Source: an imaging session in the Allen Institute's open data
# A motionless pattern sets visual cortex beating four times a second

A mouse sits still and looks at stripes that do not move. Its primary visual cortex does not settle into a steady answer. For a second or two the neurons that prefer those stripes are continuously active. Then thousands of cells quieten together and pulse in unison, 3.7 times a second, before steady activity returns. In the session described here this happened more than 700 times in an hour. In ten minutes of blank grey screen it hardly happened at all.

The rhythm resembles one known from electrical recordings, often called the mouse's version of the human alpha rhythm. Here it can be followed through 3,647 neurons at eight depths. It is mainly a loss of activity, heaviest in the deeper cells, and it leaves the cortex's report of the stimulus surprisingly readable.

## The circuit and the experiment

Signals from the eye pass through the thalamus and enter primary visual cortex mainly in layer 4. They spread up to layers 2 and 3, beneath the sparsely populated layer 1. The deepest layers project back to the thalamus, closing a loop that is prone to oscillate.

The mouse, a seven-month-old male, made the calcium indicator jGCaMP8s in excitatory and inhibitory neurons alike. The indicator was tethered to ribosomes, which concentrates it in cell bodies, and it brightens when a cell fires. A two-photon microscope imaged eight stacked planes, each 400 µm square and 46 to 318 µm deep, about 9.5 times a second. The top plane is taken to be layer 1. Below, "upper" cells are those at 85 to 159 µm, probably layers 2 and 3. "Deep" cells are those at 238 to 318 µm, probably reaching layer 4 and perhaps the top of layer 5. These layer assignments are estimates.

The session belongs to the first stage of training on a change-detection task (Groblewski and colleagues, 2020). A stationary striped pattern, or grating, fills the screen. At an unpredictable moment it switches between vertical and horizontal, with no gap, and a lick within a second earns water. Ten misses in a row bring a free drop. Each orientation comes in two versions, taken here to have the light and dark stripes swapped. The mouse saw 364 gratings in an hour, each for a median of 8.5 s. Five minutes of grey came before and after, and ten repeats of a 30-second film ended the session.

The mouse worked only briefly. It caught 18 of 32 changes in the first seven minutes and one of 297 thereafter. It still licked within three seconds for 26 of the 29 free drops offered during that long lapse. It ran for only 2% of the hour. Most of what follows therefore describes the cortex of a quiet, possibly drowsy animal that was no longer working.

## 1. The cortex alternates between steady activity and bouts of rhythm

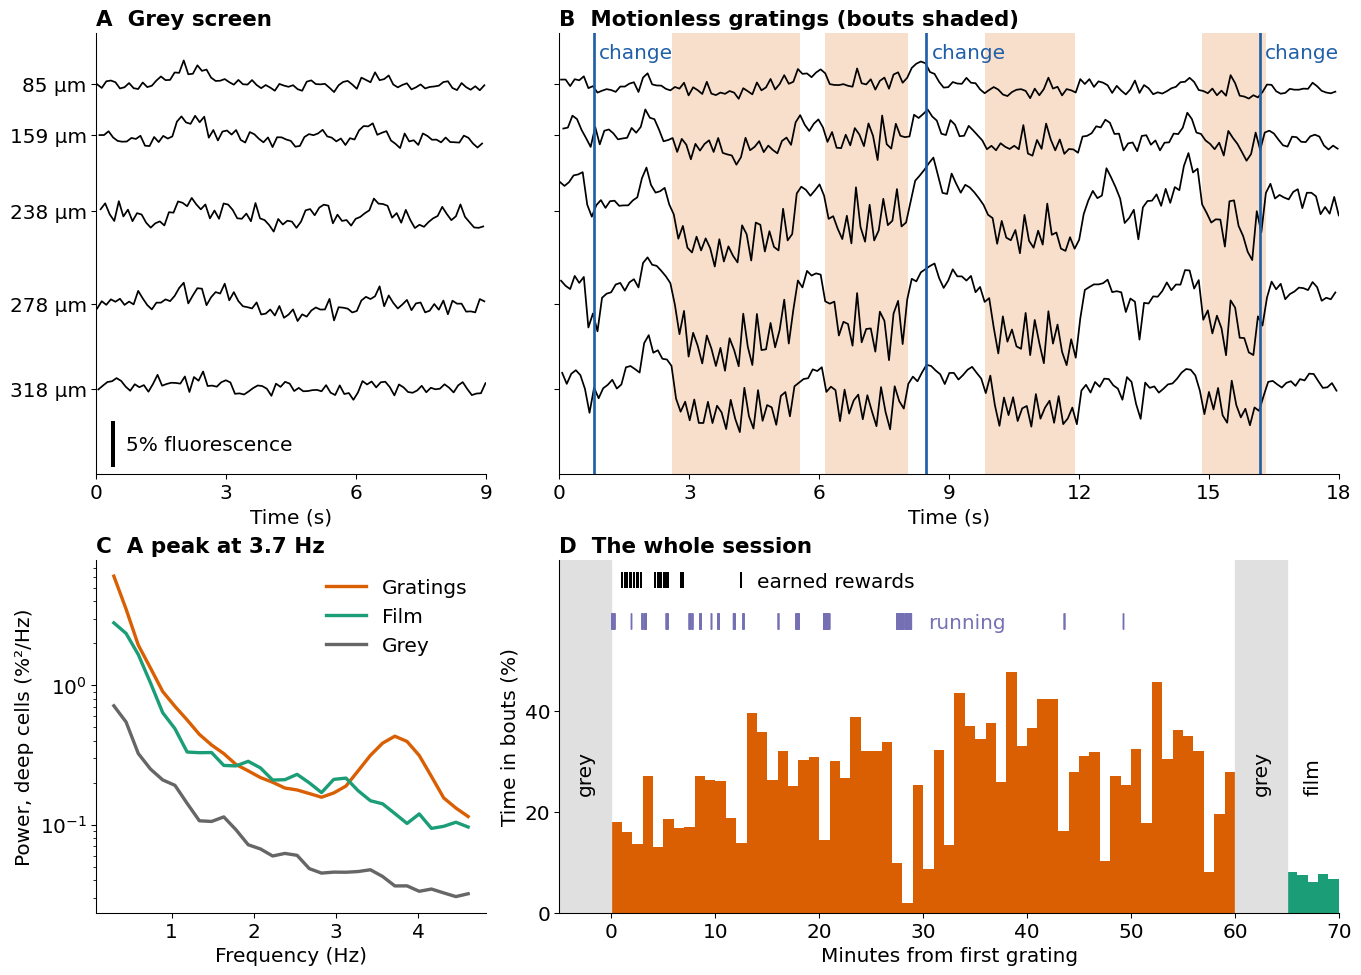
Panels A and B show the average activity of the cells at five depths, with a clear stretch of rhythm chosen for B. A bout is a period of at least two cycles in which the rhythm is stronger than almost anything seen on grey. The grating hour held 738 bouts, filling 27% of the time. Looser or stricter definitions gave 33% to 16%. The median bout lasted 1.2 s, about four beats, and the longest nearly 5 s. The median gap was 2.1 s.

The frequency was 3.7 Hz in each third of the hour. Among deep cells, power near that frequency was 9.5 times its level on grey (panel C). Of all neurons, 89% followed the beat more than chance allows. Some of that is light from surrounding tissue. Under a strict test that subtracts the whole surrounding glow, 63% still followed it.

Breathing can shake the brain at a similar rate, but shaking fits these data poorly. It should brighten some cells and dim others, yet only 0.3% of cells beat in opposition to their surroundings. It should also continue on grey. And it should not care what a cell prefers, whereas 79% of clearly tuned cells beat more strongly under their favourite grating than under their least favourite. The planes were scanned at staggered moments, and the delays between them confirm that this is not a faster rhythm disguised by slow imaging.

In other work, neurons in mouse visual cortex show visually evoked swings of membrane voltage at 3 to 5 Hz (Einstein and colleagues, 2017), and such activity has been tied to the loop with the thalamus (Nestvogel and McCormick, 2022). The bouts here are probably the same phenomenon. Their nearly constant frequency suggests a built-in time constant, such as the time thalamic cells need to rebound from inhibition. The thalamus was not recorded, however, and circuits within cortex have also been proposed as the source (Gao and colleagues, 2021).

## 2. The rhythm thrives on a pattern and a still animal

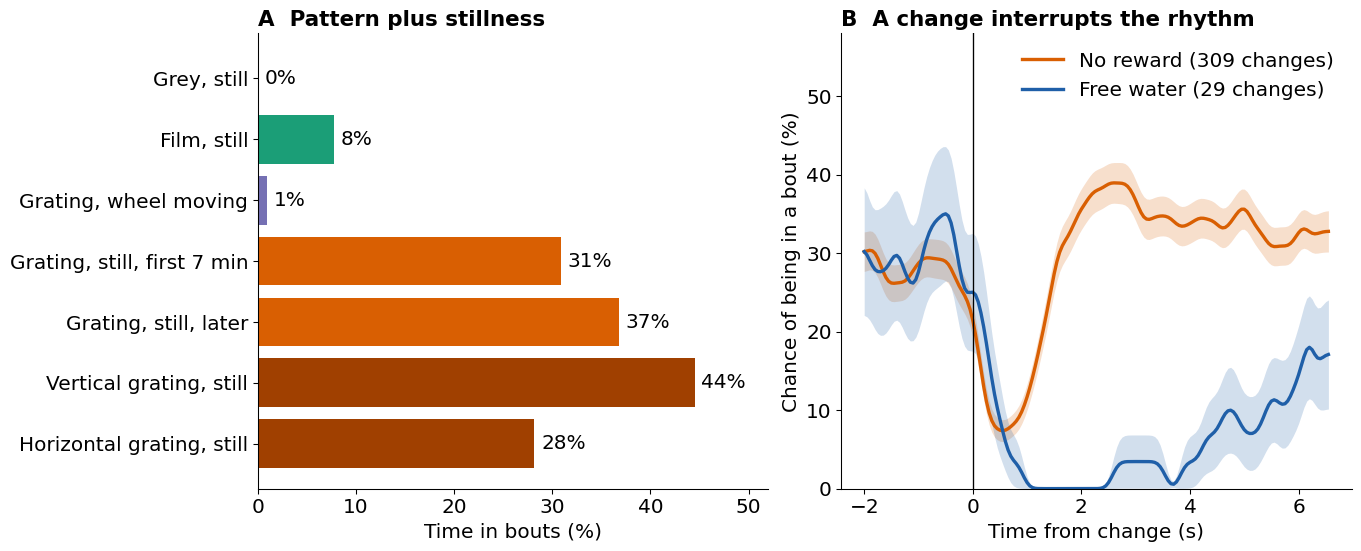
Once a grating had been up for two seconds, bouts filled 36% of the time when the mouse was still, 14% when it was licking and 1% when it was clearly moving the wheel. Stillness alone was not enough. Bouts are rare on grey by definition, but grey also lacked the peak at 3.7 Hz, despite more than eight minutes of stillness. A rhythm too weak to make cells fire would go unseen. The film produced bouts 8% of the time, without a clear peak at 3.7 Hz, so some of those may be ordinary responses to a changing scene.

It is tempting to read the rhythm as the sign of a mouse that has given up. The evidence is against that. The first bout came 22 s after the first grating appeared. During the seven minutes of work, bouts already filled 31% of the scarce still time, against 37% later, and there was no clear trend across the hour. The early minutes held less rhythm overall mostly because the mouse moved and licked more.

The pattern itself mattered, which was unexpected. Vertical gratings held the cortex in bouts for 44% of still time and horizontal gratings for 28%. The difference appeared in both halves of the session, although it narrowed. Bouts were equally strong under all four gratings, but beat slightly faster under vertical ones, at 3.8 against about 3.65 Hz.

A plausible reading is that sustained visual drive powers the oscillation, while the arousal that accompanies movement holds the circuit out of the range where it can oscillate. Other studies have found such rhythms during movement and high arousal too, so the nearly complete block seen here may not be general. The advantage of vertical stripes is unexplained. Eye position relative to a stripe's edge could contribute.

## 3. Bouts quieten deep cells most

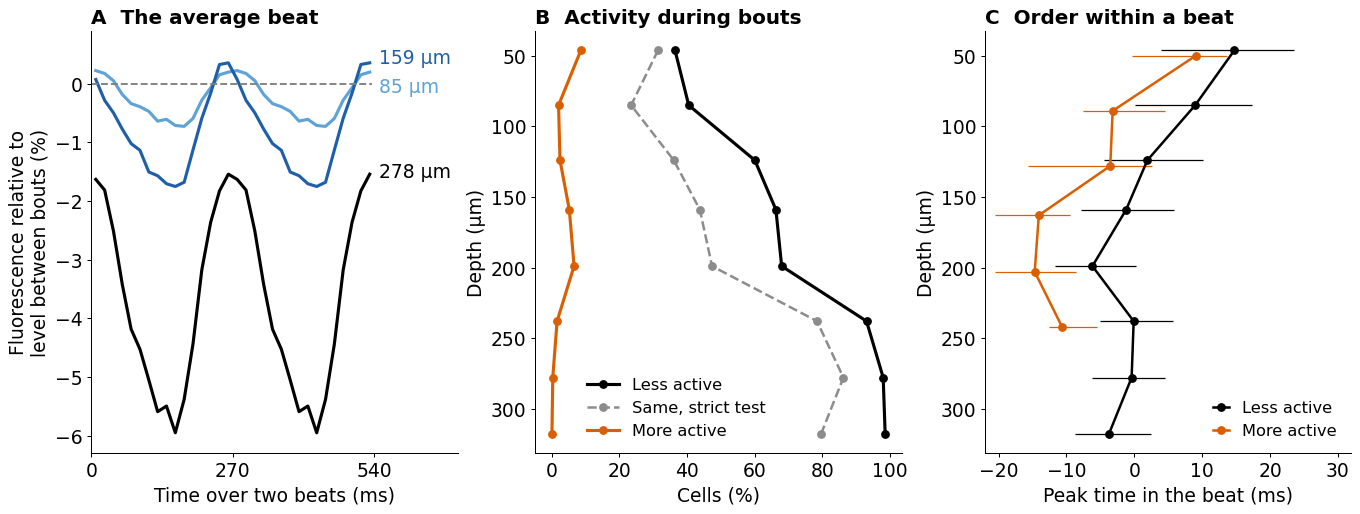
Although the rhythm is conspicuous, it adds little activity. In upper cells the crest of each beat only just regains the level held between bouts. At 278 µm even the crest falls well short (panel A).

Comparing moments within the same grating presentation, 96% of deep cells were less active during bouts, as were 56% of upper cells. The strict test gave 81% and 34% (panel B). Firing, as inferred from the calcium signal, fell to about a third of its between-bout level in deep cells and to about 60% in upper cells. In layer 1, where neurons are almost all inhibitory, it stayed at 86%.

The deep population actually dropped below its level on a blank screen. Its fluorescence stood 3.5% above baseline between bouts, 2.0% on grey and 0.5% during bouts. For about a quarter of the hour, then, these cells were on average less active with a grating in view than with nothing to see. Deep cells tended to be brighter, but that does not explain the difference with depth. Among equally bright cells, the beat was nearly twice as large at 238 µm as at 124 µm.

The switching also accounts for nearly half of what deep cells do in common. With the average effect of each grating set aside, the correlation between two deep cells over half-second windows averaged 0.09. Between bouts it was 0.05, and on grey 0.02. Upper pairs stayed near 0.03 whether or not bouts were included. Shared background light inflates these values, and the strict test cut the deep ones to 0.04, 0.02 and 0.01. Either way, much of what would look like shared noise is the circuit moving between two states.

One plausible mechanism is that cells near the input layer depend on a continuous stream from the thalamus. If that stream breaks into bursts and pauses, they lose the most. Rhythmic inhibition within cortex could produce a similar picture, and calcium signals cannot tell the two apart.

## 4. A small group gains from the rhythm and leads its neighbours

Against the general decline, 108 neurons, 3% of the total, became more active during bouts. They are a stable group. Of 87 cells that gained in the first half of the session, 82 changed in the same direction in the second. They made up 5 to 7% of the cells at 159 and 199 µm and 9% in layer 1, but only one lay deeper than 238 µm. Their beats were about 2.5 times as large as those of other cells in the top 200 µm, and few were strongly selective for a grating.

Timing within a beat was tight. Nine in ten rhythmic cells peaked within a 36 ms window of the 270 ms cycle, or about 50 ms under the strict test. Inside that window there was an order (panel C, where bars span the middle half of the cells). Cells at 199 µm peaked first, and the peak came progressively later towards the surface, reaching layer 1 about 17 ms afterwards. Deep cells peaked 5 to 8 ms after those at 199 µm. From 85 to 238 µm, the gaining cells led their suppressed neighbours by 5 to 13 ms.

This order would fit a volley that arrives at middle depths and spreads upward. One guess is that the gaining cells are inhibitory neurons that catch each volley early and cut short their neighbours' firing. They could instead be excitatory cells that respond especially well to bursts. Their identity is unknown, and differences in how fast cells clear calcium could mimic delays this small.

## 5. The stimulus stays readable during a bout

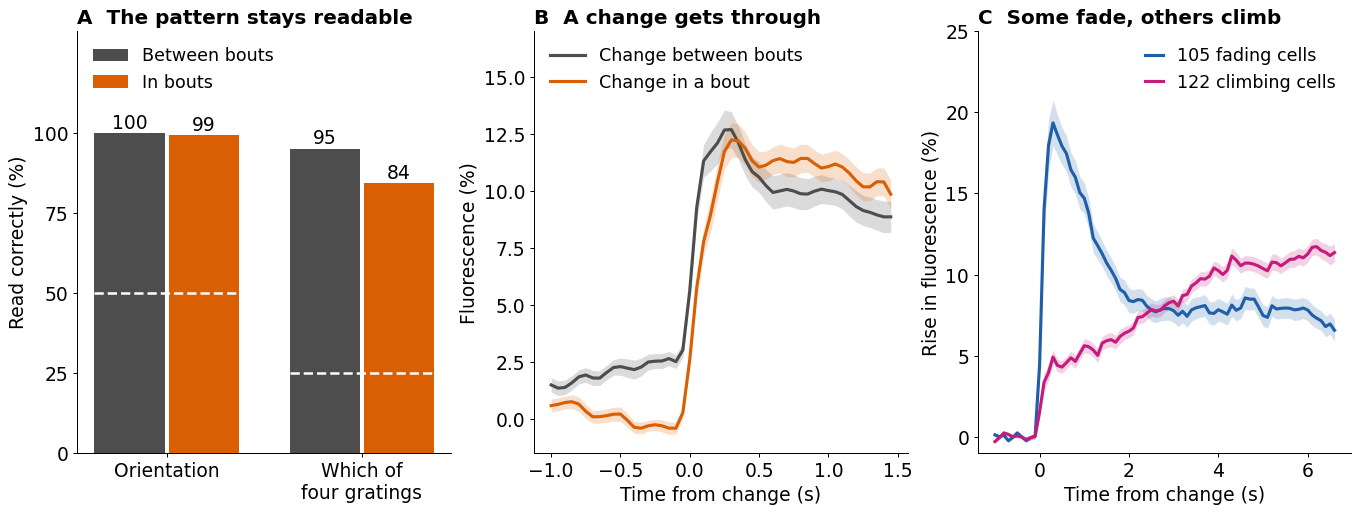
Three quarters of the neurons distinguished among the four gratings, most of them weakly. A core of 312 cells, 9% of the total, responded strongly and selectively, with at least 5% more fluorescence for their best grating than for the other orientation, a threshold that favours bright cells. Most cared where the stripes lay as well as how they were oriented. The other version of the same orientation evoked a median of only 13% of their preferred response. This is expected of classical simple cells, which have separate regions for light and dark.

Bouts cut the selective signal of these cells to 58% of its usual size. The population nonetheless kept the message. From a single tenth-of-a-second snapshot, in stretches of the session not used to learn the code, orientation could be read correctly 99% of the time during bouts and virtually always between them. Identifying the exact grating fell from 95% to 84% (panel A, where dashed lines mark chance). Accuracy was no worse more than 1.5 s into a bout, so lingering calcium from before the bout is an unlikely explanation.

This resilience depends on numbers. Random sets of 100 cells identified the grating 70% of the time between bouts and only 49% during them. Each beat probably reactivates the cells that the stimulus favours, so the pattern survives at reduced strength. A downstream neuron sampling few inputs would feel the loss far more than the whole population does.

## 6. A change breaks the rhythm and gets through

Ninety-one changes arrived during a bout. The rhythm was still running 0.7 s later after only 11% of them, compared with 35% over the same interval when nothing changed. The interruption did not require a movement or a reward, since it was much the same for the 60 changes that the mouse sat through motionless and unrewarded.

The pause was brief. After an unrewarded change, bouts were back to their usual prevalence within two seconds (second figure, panel B). A free drop of water, with the licking and shifting that followed, held them off for longer. They filled 5% of the period from two to six seconds after the change, against 35% without water.

Earlier work found that this rhythm reduces visual responses (Einstein and colleagues, 2017). Here it mainly lowered the starting point. When a change interrupted a bout, cells preferring the new grating were 29% less active over the first 0.2 s, but they began from a lower level and rose by about the usual amount. Over 0.1 to 0.6 s, they reached the same level as after changes between bouts (last figure, panel B, where time zero is uncertain by about 0.1 s). The ratio was 1.00, with a 95% range of 0.85 to 1.17. A full-screen change probably recruits enough fresh input to push the circuit out of oscillation. A faint stimulus might fare worse.

This patch of cortex therefore went on registering the changes that the mouse let pass. Responses were about 1.5 times as large during the working minutes as later, which could reflect arousal, movement or adaptation. But the 19 changes it caught evoked no larger response than the 14 it missed while working. Only two of those 33 fell in a bout, too few to show whether the rhythm affects perception.

## 7. As some cells fade, others climb

How much the cortex adapts to a held grating depends on which cells are counted. Four to six and a half seconds in, the 312 strongly selective cells kept 94% of their early response, but their selection favours sustained activity. The roughly 350 cells that were strongly selective in the first second kept only about 40%. Taken together, the 600 or so that were strongly selective either early or late kept about three quarters.

Even the 312 contain two opposite trends, which form the ends of a continuum (last figure, panel C). In 105 cells the average response peaked within about 0.3 s and then fell by just over half. In 122 others it started small and grew 2.5-fold on average, taking nearly four seconds to approach its plateau. A cell's tendency was highly repeatable across separate sets of trials, with a rank correlation of 0.92. The climb persisted when bouts and body movement were excluded, although eye movements could contribute. It is not simply a sluggish indicator, because the climbing cells lost half their signal within about 0.3 s once their grating disappeared. It also continued long after the mouse stopped working, which argues against anticipation of reward.

The cells that announce a grating are thus partly different from those that carry it seconds later. A similar mix of weakening and strengthening responses has been traced to different classes of inhibitory neuron in mouse visual cortex (Heintz and colleagues, 2022). The climbing cells may be gradually released from inhibition as their neighbours tire.

## The cells that stayed out, and what remains open

Only about 200 neurons, 6%, showed no reliable response to the gratings, the changes or the film. They lay near the surface, making up about a fifth of the cells at 46 and 85 µm and almost none of the deep cells. Only 1% tracked wheel movement, and only 11% followed the beat under the strict test. Many were probably just too dim to measure well. Down to 159 µm, 15% of the dimmest quarter of cells seemed unresponsive, against 1% of the brightest quarter.

All of this comes from one patch of cortex in one mouse, without measurements of pupil size or gaze. Familiar stimuli are known to promote similar oscillations (Gao and colleagues, 2021), but one session cannot say whether training built this one. What it does show is that a constant image need not produce a constant cortical state. In this animal the cortex dropped every few seconds into a quieter, pulsed form of the same representation. A new image or a movement could cut that short, but about four bouts in five ended with neither.

